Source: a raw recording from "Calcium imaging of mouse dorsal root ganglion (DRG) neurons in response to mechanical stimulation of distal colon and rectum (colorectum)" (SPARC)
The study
The authors remove mouse colorectum, spinal nerves and T12 to S1 DRGs still connected, keep them in 32–34°C Krebs solution, and image ganglia while the colorectum is distended, sheared by fluid flow or exposed to chemicals, to characterize its sensory neurons and locate them among the ganglia.

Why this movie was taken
It is one of many recordings covering ganglia, focal layers and stimuli; it was not chosen for what it shows. S1 ganglion, male, 17.2 weeks, saline group. VGLUT2 sensory neurons express GCaMP6f (brighter when calcium rises); only a small share of a ganglion's neurons serve the colon. The stimulus, read from the file name, is probably graded distension (15 to 60 mmHg); onset times are not recorded. Top: widefield fluorescence, reduced in size. Bottom: same field, aligned, each spot's rise over its baseline relative to its surroundings (white 4%), lightly smoothed; it hides field-wide changes, and focus shifts, movement or debris can light it up. Rings or crescents when tissue shifts are probably dust. 175 frames, about 35 s (timed from this mouse's other recordings), one in 12 kept, so brief events can be missed. Scale not recorded.

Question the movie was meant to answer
Do any neurons in this ganglion change calcium during the recording, and if so which, when and for how long?

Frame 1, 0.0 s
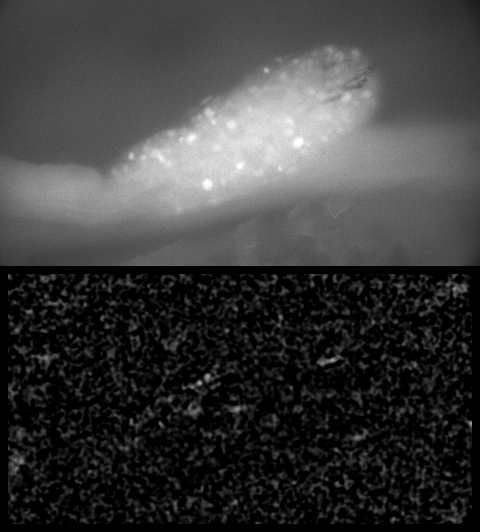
The S1 ganglion holds the cell bodies of sensory neurons, seen as many rounded somata packed in a spindle-shaped swelling on a paler strand of nerve and root. Each is pseudounipolar: one axon branch runs to the periphery, the other to the spinal cord. In mice, colorectal afferents reach S1 through the pelvic nerve. Stretch opens mechanically gated channels in their endings in the gut wall; if spikes result, they travel inward and can invade the soma, where voltage-gated channels admit calcium and GCaMP6f brightens. Distension, the probable stimulus, should therefore pick out the few colon-supplying neurons with mechanosensitive endings, perhaps at different pressure thresholds.

For now the ganglion looks largely quiet. A few somata stand out, but steady brightness may reflect more indicator, higher resting calcium or a position nearer the focal plane, so it does not show firing. The rise map is near its noise level almost everywhere. Its clearest signals are weak: two small spots over bright somata at the ganglion's margin, and a short streak beside dark strands at one end. The streak is probably slight tissue movement; the spots could be that or a small calcium elevation, and only their time course will tell.

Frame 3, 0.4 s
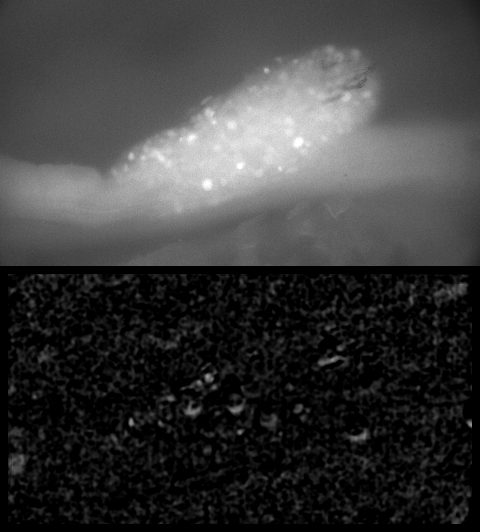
The ganglion is holding still, and no neuron has convincingly started to fire. Several rise signals look sharper than at 0 s, mostly because that first frame is noisier, while the tissue does not shift measurably. Many are crescents bright on the same side, including one over the nerve strand outside the cluster of somata, where no cell body is visible. Calcium entering a neuron should fill its soma as a compact spot, so shared one-sided edges fit a ganglion sitting slightly away from the position used as baseline, against fixed dust. The streaks along the dark strands fit the same offset.

Weak spots also appear over several already bright somata, and the two at the margin persist. Bright cells give the largest false rises when position or focus differs from baseline, so their joint appearance makes that offset the likelier cause, though a small calcium rise in one of them is not excluded. With the tissue at rest, nothing yet indicates that the gut is being stretched.

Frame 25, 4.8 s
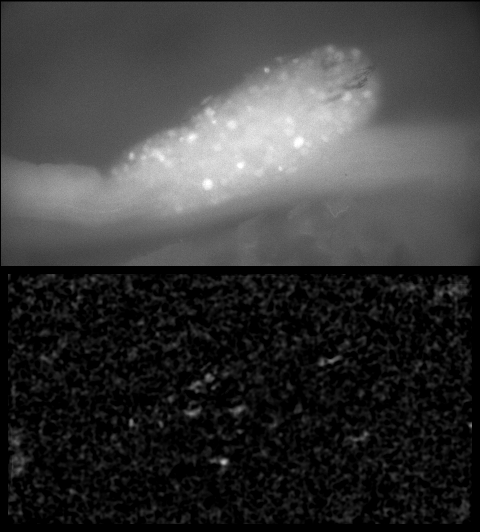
Two small neighbouring neurons have probably begun to fire near the ganglion's lower margin, beside a very bright soma. Their compact spots rise together from about 2.8 s and fade by about 3.6 to 3.8 s. The one nearer the bright soma then flares at 4.2 s and the farther one at 4.8 s, so each keeps its own timing. The ganglion does not move before about 4.4 s, so the early flares cannot be movement, and two fixed places that brighten and fade separately fit two cells better than one drifting particle.

Each rise lasts about a second or less. In this kind of preparation GCaMP6f can resolve single spikes up to about 4 Hz (PMC6513768), so a few spikes could be enough. Neither cell is distinct in the fluorescence view; both may be dim or lie below focus.

At about 4.4 s the ganglion is pulled slightly, by about a sixth of a large soma's width, and the crescents weaken. This could be the gut starting to distend, or bath flow. Because firing came first, those early spikes need another cause, perhaps spontaneous activity. The two earlier marginal spots have not grown.

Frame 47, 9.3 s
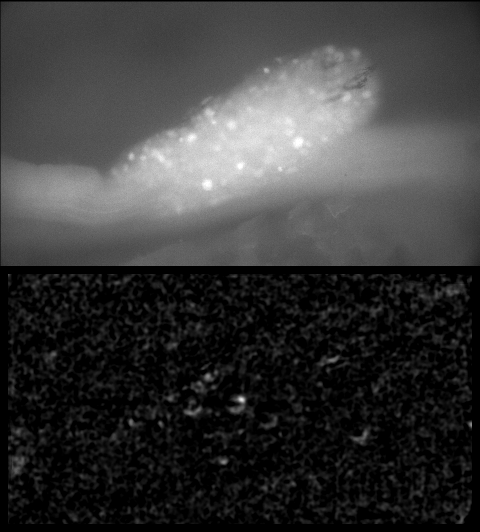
A third neuron, deep among the somata in mid-ganglion, has started to raise its calcium. Its spot rises from about 7.8 s, is strong by 8.4 s and stays bright to 9.3 s. It sits on the edge of a dust crescent, but the ganglion holds almost still through this rise, and similar crescents elsewhere gain no such spot, so tissue shift explains it poorly. A dim or deeper soma firing repeatedly would fit; the fluorescence view shows no distinct new bright cell.

The lower-margin pair keeps firing in brief bouts. Both go quiet by 5.6 s. Both are bright at 7.5 s, when the neuron nearer the very bright soma reaches its strongest rise so far; that one fades by 8.5 s, while the farther one flickers on to 8.9 s and brightens again at 9.3 s. Two cells active together look like one elongated patch.

The ganglion has held its slightly pulled position since about 4.4 s. If that marks gut distension, the mid-ganglion neuron answered more than 3 s late, which suits a slowly recruited ending or an unrelated burst. Most somata show no growing rise.

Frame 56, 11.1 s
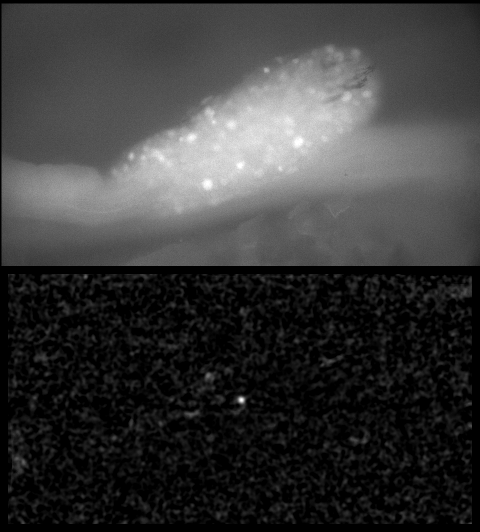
The mid-ganglion neuron holds its calcium high, on a plateau from about 9.7 to 10.9 s before easing slightly at 11.1 s. The ganglion eases back at about 9.4 s, after roughly 5 s in its pulled position, and the soma signal carries on through that change. The crescents fade only as the tissue is pulled again at about 11 s. Movement should have changed them together, so a calcium rise in one soma is much the better explanation.

The rise has lasted more than 3 s. In this kind of preparation GCaMP6f can separate single spikes up to about 4 Hz (PMC6513768), so a plateau this long points to repeated firing, perhaps with slow calcium clearance. The map nears its ceiling, but the fluorescence itself levels off nearly 5% above its surroundings. Firing that outlasts the pull does not follow stretch closely.

At the lower margin the pair fires once more in turn, the farther neuron peaking at 9.5 s and the nearer at 9.9 s, and both are quiet by about 10.7 s. No other soma shows a comparable rise.

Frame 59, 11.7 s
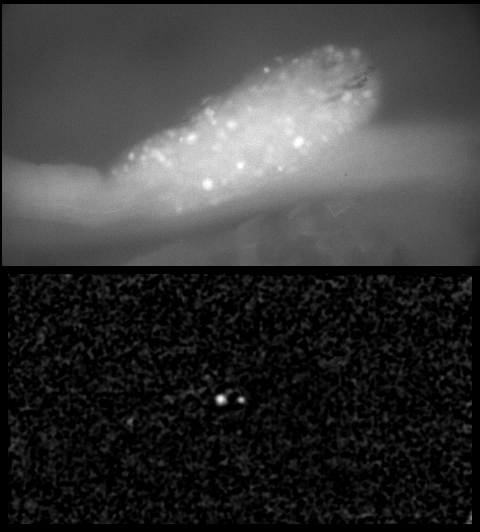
A second mid-ganglion neuron now raises its calcium beside the first. Its signal begins at 11.1 s and climbs to near its peak by 11.7 s as a broad, round spot that suits a whole soma filling with calcium. A climb over about 0.6 s is slower than GCaMP6f's usual response to one spike, so several spikes probably add together.

The rise starts as the ganglion is pulled again, farther than before, to nearly half a large soma's width from its starting position. If the pull comes from the distending gut, this onset would suit a stretch-sensitive ending with a higher threshold; coincidence with spontaneous firing is not excluded. Movement itself explains the spot poorly, because the crescents and weak spots elsewhere fade as the tissue shifts.

The first neuron's spot stays in place and dims by about a quarter, probably as firing slows and calcium is cleared. Elsewhere, DRG neurons can be coupled through satellite glia, but closeness alone does not show that here. Most other somata stay quiet.

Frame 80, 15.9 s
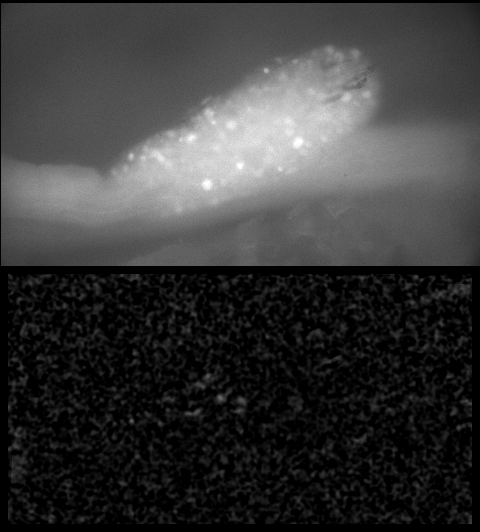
The first mid-ganglion neuron is slowly clearing its calcium, while the second fires a fresh volley before it too declines. The first falls gradually, to about half its peak by 13.7 s and about a third by 15.9 s. The second stays near its peak to about 12.3 s, drops to half by 13.5 s, then climbs back almost to its peak by 14.7 s, which points to renewed spikes. It then falls to about a third by 15.9 s. Both remain above baseline after roughly 8 s and 5 s.

The ganglion holds its pulled position until about 15.8 s and then eases back, so the second neuron's dip and recovery happened with almost no movement. Its final decline also began before the release, as an adapting ending or a self-limited burst would do. Two pulls of about 5 s each resemble the 5 s pressure steps this laboratory uses (PMC6513768), so they probably mark distension, although no pressure is recorded.

At the lower margin the farther small neuron gives weak blips near 13.7 and 14.5 s, too small to be secure.

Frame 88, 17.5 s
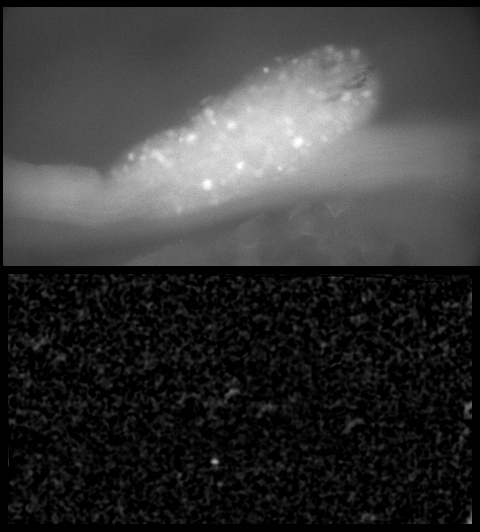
Activity is ending in the mid-ganglion pair and has resumed in both small neurons at the lower margin. The second mid-ganglion neuron is near baseline by about 16.5 s. The first clears more slowly and reaches it by about 17.3 s, roughly 9 s after it began to rise. A faint crescent beside them blurs the last part of both declines.

At the lower margin the neuron farther from the very bright soma rises first, from 16.1 s to a peak at 16.7 s, and fades by 17.3 s. The nearer one starts at about 16.5 s and is still climbing at 17.5 s. This handover took place while the tissue was still, and the nearer cell kept rising as the ganglion was pulled a third time at about 17.4 s, so movement explains neither. In this ganglion's other recordings the same two places also brighten and fade independently, even during fluid flow without such pulls, which supports two real neurons over debris.

Their firing between two pulls, as well as during them, suggests drive independent of distension, probably spontaneous.

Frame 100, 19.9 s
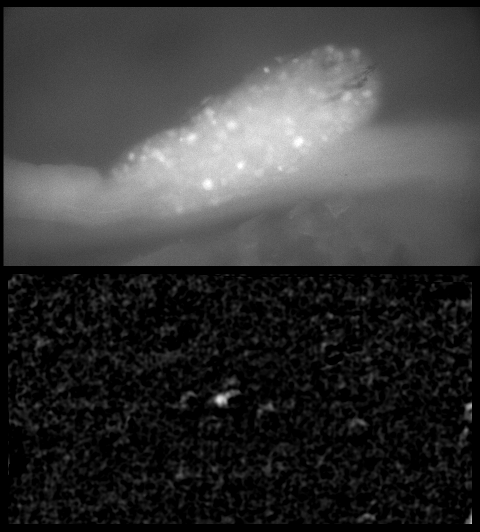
The second mid-ganglion neuron has started a new bout of firing, about 2.5 s after it returned to baseline. Its soma signal starts at 18.9 s, peaks near 19.7 s and is still strong at 19.9 s. It lies where that cell was active before, well away from the first neuron, which stays quiet. The crescents had returned by 17.9 s and stay roughly steady, so this later, compact rise is hard to blame on shared movement. A faint line crossing the field there, probably from the camera, may distort its lower edge.

The ganglion has been held since about 17.4 s at its farthest position yet, about three quarters of a large soma's width from the start. If the gut is distended, the neuron answered about 1.5 s late; spontaneous bursting would fit as well.

At the lower margin the nearer small neuron peaks at 17.9 s and fades by about 19 s, while the farther one rises from 18.3 s, peaks at 19.1 s and is quiet by 19.7 s. Their two places stay fixed, so these are two cells firing in turn rather than one particle shifting.

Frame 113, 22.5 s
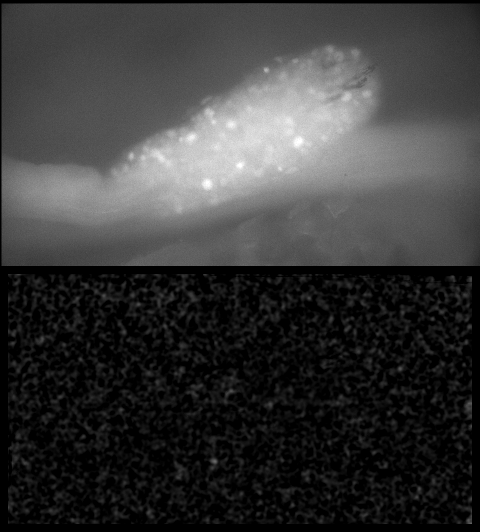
The second mid-ganglion neuron has probably stopped firing again, and its soma is clearing calcium. Its spot weakens from 20.1 s, is faint by 20.9 s and is near baseline by about 21.1 s, leaving only the crescent beside it. The ganglion keeps its pulled position until about 22.3 s, so the soma signal decayed separately from movement, strengthening the case for calcium. The bout lasted about 2 s, shorter than the earlier elevations, perhaps because fewer spikes admitted less calcium. If stretch was sustained, the ending stopped firing before it ended.

Between 22.3 and 22.5 s the tissue eases part of the way back, again after about 5 s, and nearly all the crescents vanish. With that interference gone, almost every soma looks quiet.

At the lower margin the small neuron nearer the very bright soma fires again. Its spot appears at 22.0 s, before the tissue eases, peaks at about 22.2 s and is still visible at 22.5 s, so the movement did not cause it. A separate weak spot over another marginal soma, strongest near 21.1 s, falls with the release and is probably movement.

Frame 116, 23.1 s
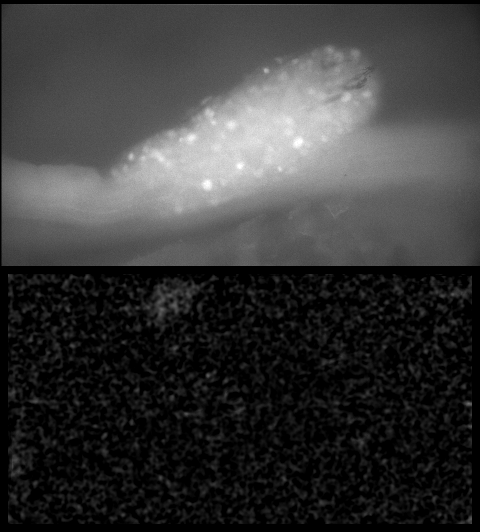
The sensory neurons are now mostly quiet, and none has clearly begun to raise its calcium. The mid-ganglion pair stays near baseline, with only weak streaks around it. At the lower margin the small neuron nearer the very bright soma finishes its brief bout, its signal falling steadily from 22.5 s into the noise by about 23.1 s. The whole event lasted about a second, which suits a few spikes followed by clearance.

The ganglion rests part of the way back toward its starting position. If the pulls mark distension, this is probably a gap between pressure steps, and the quiet is what a stretch-driven neuron would show; the lower-margin cell had fired across the release, so it does not follow that pattern.

The largest new rise, a broad, diffuse patch strengthening from 22.7 to 23.1 s, lies in the bath outside the ganglion, where no somata are visible. It is therefore not neuronal firing, and is probably out-of-focus material drifting past or a change in background light. A tiny spot over a marginal soma at 22.9 to 23.1 s barely exceeds the noise.

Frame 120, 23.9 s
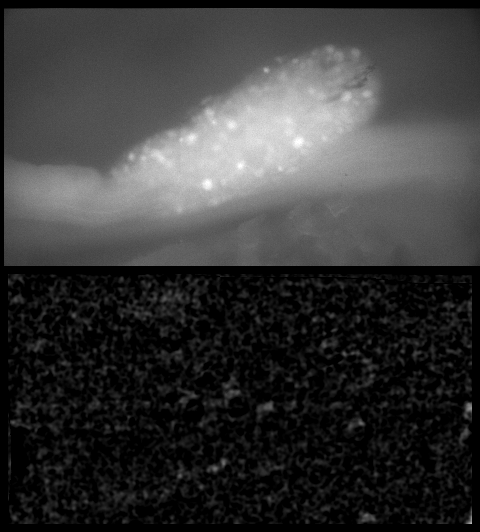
The ganglion is pulled again, for the fourth time, and no mid-ganglion neuron shows a secure new calcium rise. Most somata stay near baseline through 23.5 s. By 23.9 s the field has shifted, and weak one-sided signals return together in mid-ganglion, beside a bright soma, over the nerve strand and in tissue beyond the ganglion. Their appearance where no somata are visible points to movement rather than shared firing.

The pulls now begin about every 6.5 s and each displaces the ganglion farther than the last, with partial recovery between. That regular staircase fits stepped distension of the colorectum better than irregular gut contraction or bath flow, so this is probably the highest of four pressures, although no pressure was recorded.

A small spot at the lower margin, at the place of the farther small neuron, starts faintly at about 23.6 s, just before the shift. It could be a few spikes, but overlap with the movement leaves it uncertain. A patch near the mid-ganglion pair starts at about the same time and looks like the returning crescent. The bath patch spreads and fades.

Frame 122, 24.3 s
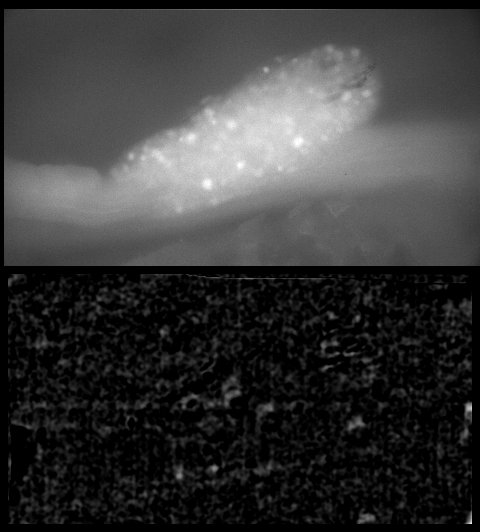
The ganglion is still being drawn into its new position, and the mid-ganglion pair has not resumed firing. The patch near that pair neither grows nor rounds up into a soma-like spot by 24.3 s. Meanwhile one bright soma gains a hollow ring and the streaks along the dark strands sharpen. Calcium filling a soma should light its centre, so these edges fit movement or a slight focus change.

At the lower margin, a spot over a dim soma farther along the margin grows from near noise to clear between about 23.7 and 24.3 s. It rises in step with the tissue's displacement, and the same soma brightened during the previous pull and dimmed on its release, so movement is the likelier cause. The small neuron farther from the very bright soma peaks near 24.0 s and is already fading by 24.3 s while the tissue stays shifted. That separate decline allows a few spikes there, but the signal is too small and too close to the shift to be secure.

The bath patch is gone by 24.1 s.

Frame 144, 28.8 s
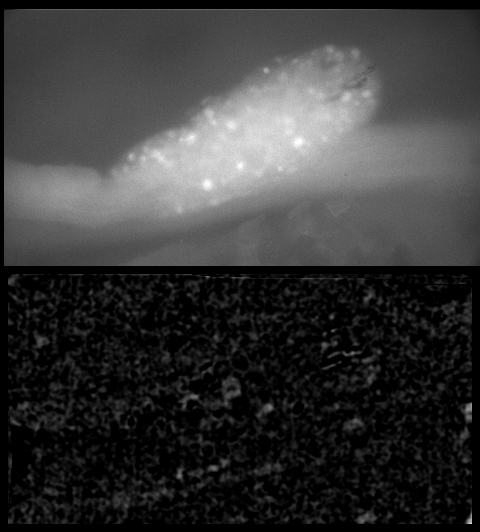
Two neurons fire briefly while the ganglion is held in its most displaced position, about one large soma's width from where it began. The second mid-ganglion neuron gives a small round rise at 27.5 to 28.0 s, at the same place as its earlier bouts and about a third as strong. At the lower margin the small neuron nearer the very bright soma flares from 26.4 to about 27.2 s. The tissue is steady throughout, so movement explains neither, and each lasts under a second, as a few spikes would. The farther lower-margin neuron gives weaker blips near 25.5 and 28.6 s that are not secure.

Most other signals, in mid-ganglion, over the nerve strand and along the dark strands, keep the same hollow or one-sided shapes until about 28.6 s and fade together from 28.8 s. This plateau fits tissue staying shifted. The spot over the dimmer marginal soma holds with them, so it is probably movement too.

If this is the strongest distension, it evokes little firing: the second mid-ganglion neuron responds far less than during the earlier pulls, and the first not at all.

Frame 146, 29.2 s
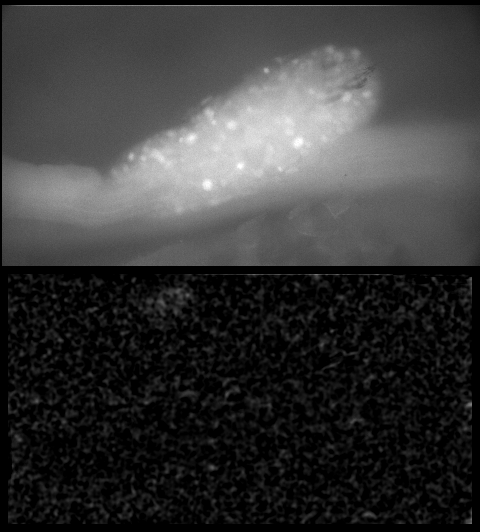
The ganglion is easing part of the way back, as after each earlier pull, and its neurons look quiet as it settles. Between 28.8 and 29.2 s the hollow and one-sided signals in mid-ganglion, over the nerve strand and along the dark strands fade together, leaving faint arcs. Such a shared decline fits relaxing tissue better than many neurons clearing calcium at once. The pull lasted about 5 s, like the three before it, so gut pressure has probably just been released.

At the lower margin, the spot over the dimmer soma is still visible at 29.0 s but near noise by 29.2 s. It did not outlast the displacement, so slow, sustained firing there is unlikely. The patches strung along the margin also go, leaving one faint spot beside the very bright soma that is too close to noise to count as a response. The mid-ganglion pair shows no new bout.

The only new rise, a diffuse patch at 29.2 s, lies in the bath beyond the somata, so it is not neuronal; drifting out-of-focus material or uneven light is likelier.

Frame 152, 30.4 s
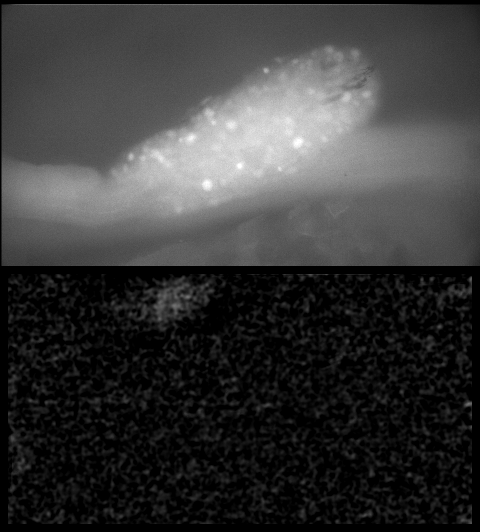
The ganglion has settled, and its sensory neurons are quiet apart from weak flickers. It rests well short of where it began, displaced by nearly half a large soma's width, so the attached tissue has not fully recoiled after the probable distension. The faint mid-ganglion arcs linger to about 30.0 s and then disappear.

The mid-ganglion pair stays at baseline, about 2 s after the second neuron's last small rise. The ganglion stood at nearly this same position while both neurons were bright earlier, yet neither spot is present now, which confirms that those signals came from the cells and not from position. At the lower margin the farther small neuron may flicker weakly near 30.0 s, but too close to noise to infer spikes. With pressure probably released, little firing is expected from stretch-sensitive endings.

The only growing signal is the bath patch, which strengthens until about 30.0 s and then holds. No somata lie there, so it is not neuronal. Because it broadens almost in place, uneven background light or slowly moving out-of-focus material fits better than material drifting quickly past.

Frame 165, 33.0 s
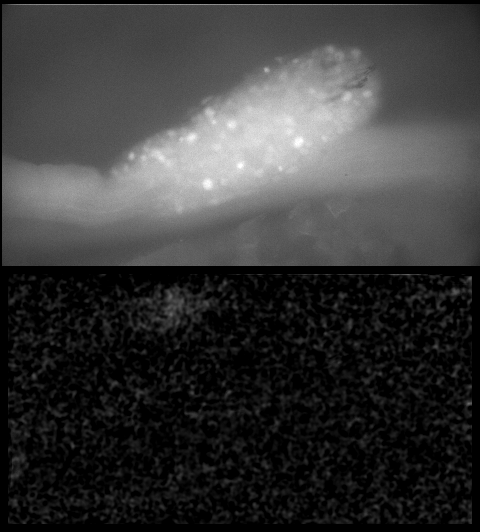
The ganglion's sensory neurons stay quiet, and no soma shows a rise that grows or persists by 33.0 s. Faint arcs return in mid-ganglion at about 30.8 s, remain near noise until about 32 s and are lost by 33.0 s. They stay thin and one-sided rather than filling a soma, so a small tissue shift fits better than renewed firing. The first mid-ganglion neuron has been near baseline for about 16 s and the second for about 5 s. At the lower margin the farther small neuron may flicker near 31.8 to 32.0 s, barely above noise, and the nearer one is silent.

The tissue keeps its partly returned position, so no further pull has come. Quiet after the last probable pressure step suits endings no longer stretched, but the pair was also sparsely active before, so occasional spontaneous bursts would explain the pause equally well. Neurons firing only a few spikes, or lying deep below focus, could still be missed.

The patch in the bath stays in place and dims slightly, which fits uneven background light or slow out-of-focus material, not neurons.

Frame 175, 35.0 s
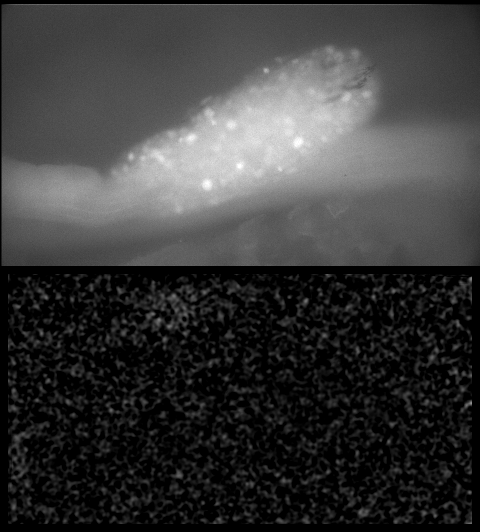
One small neuron fires again in the otherwise quiet ganglion. The lower-margin cell nearer the very bright soma brightens at 33.8 s, peaks at 34.0 s and fades over about half a second, at the same place as its earlier flares and with the tissue still. A few spikes would fit, and since the last pull ended about 5 s earlier, it did not need ongoing distension. A spot over a dim marginal soma at 35.0 s barely clears the noise, which is coarser in this last frame. The bath patch persists where no somata lie, so it remains non-neuronal.

Over the whole recording, four neurons are well supported. The first mid-ganglion neuron was active from about 8 to 17 s. The second was active from about 11 to 16.5 s, from 19 to 21 s and briefly near 27.6 s. The lower-margin pair fired brief, largely independent bouts before, during and between four probable pressure steps. Only the second mid-ganglion neuron confined its firing to the pulls, and it fired less with each, so its link to stretch remains a guess; the other three look at least partly spontaneous.

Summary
The S1 ganglion houses sensory somata whose peripheral axons include a few supplying the colorectum. If stretch opens mechanically gated channels in those endings, spikes can invade the soma, admit calcium and brighten GCaMP6f. Four neurons showed convincing rises; most somata showed none. One mid-ganglion neuron rose from about 7.8 s, held a plateau to about 11 s and cleared slowly by about 17 s. A close neighbour rose from 11.1 s, dipped, recovered almost to its peak at 14.7 s and was near baseline by 16.5 s. It fired again from about 18.9 to 21.1 s and weakly at 27.5 to 28.0 s. Two small neurons side by side at the lower margin fired brief, largely independent bouts from about 2.8 s to the last clear one at 34.0 s. The ganglion was pulled four times for about 5 s each (from about 4.4, 11, 17.4 and 24 s), farther each time and with partial recovery between. This staircase probably marks the four distension steps: the laboratory uses 5 s steps of 15, 30, 45 and 60 mmHg (PMC6513768), and the same staircase appears in this ganglion's other distension recording but not in its fluid-flow recording.

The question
The movie answers which, when and for how long, within its sampling. The two mid-ganglion neurons changed calcium for about 9 s, and for about 5 s, 2 s and half a second. The 11.7 s frame shows both together; 14.7 s shows the second neuron's recovery and 19.7 s its second bout. The lower-margin pair is clearest at 7.5, 16.7, 17.9 (nearer cell) and 19.1 s (farther cell), usually for a second or so. These spots keep fixed places and rise while the tissue is still. The 28.0 s frame shows what movement looks like instead: hollow and one-sided edges. None of the four cells is distinct in the fluorescence view, and skipped frames blur the timings. Nothing here proves that any of them serves the colorectum. The lower-margin pair fired before the first pull, between pulls and after the last, and the first mid-ganglion neuron outlasted the pull in which it began.

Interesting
1. The second mid-ganglion neuron fired during the second, third and fourth pulls, and not clearly at other times. That would suit a high-threshold stretch-sensitive ending that fatigues, since each bout was shorter. Confidence is low: its onset matched one pull but lagged the next two, and in other recordings of this ganglion it also fired outside the pulls and during fluid flow. Repeated distensions with logged pressure, and tracing from the colon, would test this.

2. The lower-margin pair fired in brief bouts without regard to the pulls, and the same places were active in this ganglion's other recordings. Intrinsic bursting in two neighbouring neurons is the likeliest explanation; confidence that they are real cells is high, in the cause moderate. Cutting the pelvic nerve while recording would show whether the firing needs the gut.

3. The two mid-ganglion neurons lie side by side and rose about 3 s apart. Coupling through satellite glia is possible, but in another study dye coupling of mouse DRG neurons to glia around neighbouring neurons was absent at 3 months and appeared with age (PMC9916822). In this animal of about 4 months, different thresholds or chance are at least as likely. Confidence in any link is low; gap-junction block would test it.

